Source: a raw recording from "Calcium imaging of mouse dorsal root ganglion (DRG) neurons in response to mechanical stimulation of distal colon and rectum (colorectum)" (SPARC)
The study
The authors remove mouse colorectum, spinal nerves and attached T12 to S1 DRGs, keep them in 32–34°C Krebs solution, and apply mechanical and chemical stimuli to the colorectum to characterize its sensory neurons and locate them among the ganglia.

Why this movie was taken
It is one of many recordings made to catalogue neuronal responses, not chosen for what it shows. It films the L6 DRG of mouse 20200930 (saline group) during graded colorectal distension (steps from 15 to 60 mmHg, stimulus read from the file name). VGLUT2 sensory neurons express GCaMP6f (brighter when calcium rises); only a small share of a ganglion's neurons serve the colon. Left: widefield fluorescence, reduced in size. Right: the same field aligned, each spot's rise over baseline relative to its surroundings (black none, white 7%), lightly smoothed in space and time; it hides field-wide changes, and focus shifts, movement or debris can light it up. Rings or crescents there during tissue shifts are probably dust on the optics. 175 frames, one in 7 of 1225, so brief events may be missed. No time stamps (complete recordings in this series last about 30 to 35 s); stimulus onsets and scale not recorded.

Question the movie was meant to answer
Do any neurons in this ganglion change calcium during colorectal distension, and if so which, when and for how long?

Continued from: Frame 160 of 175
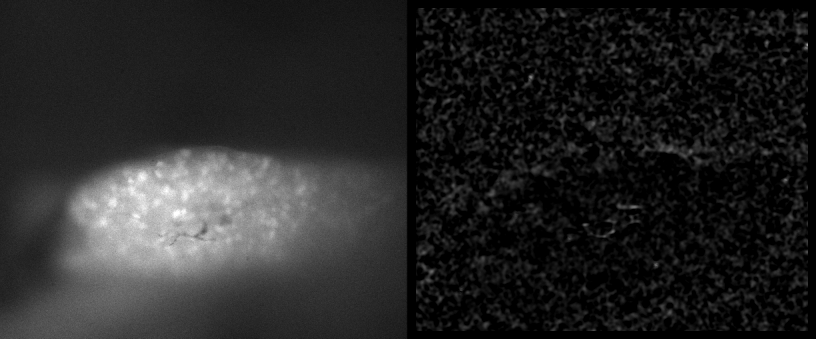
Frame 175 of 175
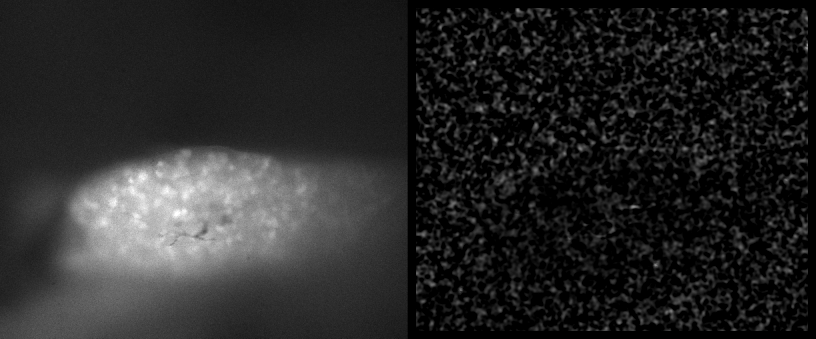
The L6 neurons stay at rest to the end of the recording. Over the last 3 s or so, if it has the usual length, no soma brightens and keeps its outline. The border at the shoulder alternates between a thin line and a diffuse band reaching into blurred tissue, then sinks into stronger speckle in the last sample. That speckle covers the empty bath too, so it is noise rather than neuronal activity, and the band's loss there cannot be read as calcium clearing.

The movie therefore shows no separable distension response through what were very probably four pressure steps, read from four timed, growing pulls on the ganglion (frames 7 to 31, 40 to 64, 73 to 96 and 105 to 129). The only soma-sized candidates, the blunt-end and arc patches, rose with the fourth pull, followed the debris outlines throughout and fell when it was released, so refocusing probably explains them. Colonic afferents may be absent from this focal layer, too deep, too weak or too brief to catch. A focused neuron firing strongly at any of the four steps should have been seen.

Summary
The L6 ganglion houses sensory somata whose peripheral axons reach pelvic organs, skin and muscle. Distension should make colonic afferents fire; spikes invading a soma open calcium channels, and GCaMP6f brightens. Here dozens of VGLUT2 neurons were in view, but none showed a separable calcium rise. The ganglion itself was pulled toward its convex side four times, each pull larger than the last: frames 7 to 31, 40 to 64, 73 to 96 and 105 to 129. Each lasted 24 to 25 samples and started 33 samples after the one before. If each is a 5 s step, as published for this preparation (PMC6513768), a sample is about 0.2 s, the recording about 35 s and the steps begin near 1, 8, 14.5 and 21 s. Between pulls the ganglion returned to rest and its convex margin brightened as a shared edge. The fourth pull also changed focus or tilt, so blunt-end patches and an arc rose together with outlines around inert debris, then fell with them on release. The ganglion ended slightly offset sideways.

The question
The movie answers most of it. The distension steps can be timed indirectly from the pulls, although no pressure trace confirms them. No neuron in this focal layer can be named as a responder, so no response onset or duration can be given. The only soma-sized candidates, the blunt-end and arc patches, rose to about 70% of their strength within one sample of the fourth pull, lost about two thirds within two or three samples of its release, and followed the debris throughout. Refocusing probably explains them. Artificial transients of 3% or more would have been detected, but not those of 2%. Strong responses in focused neurons are unlikely; weak, brief, deep or field-wide ones are not excluded, nor is tonic firing hidden under the fourth-pull pattern.

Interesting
1. Displacement is graded with the step, at roughly 0.35, 0.55, 0.7 and 1 soma width. Another L6 focal layer and the L5 ganglion of this mouse move at nearly the same samples; a third L6 recording follows only partly. The colorectum probably tugs the ganglion through its nerve as pressure rises. Confidence is high in timing and grading, and moderate to high in this cause. Test: synchronize pressure with displacement, then repeat with the nerve slackened or cut.

2. Depth may decide whether a responder is seen. In another focal layer of the same ganglion (Lyr1), one round soma stayed quiet in the first two steps, rose by about 3 to 4% in the third and 6% in the fourth, and faded over about a second or more after the third. It built over several samples, unlike the abrupt patches here, as a high-threshold afferent should. The same place in this layer stayed flat. Confidence that it is neuronal is moderate to high. Test: image volumetrically during the same steps, with retrograde labelling of colonic neurons and lidocaine on the nerve.

3. Neighbouring somata differ persistently in resting brightness. This could reflect expression, depth or resting calcium, and may bias which afferents are detectable. The difference is clear; its cause is uncertain. Test: ratiometric imaging, then potassium depolarization to measure each neuron's response range.

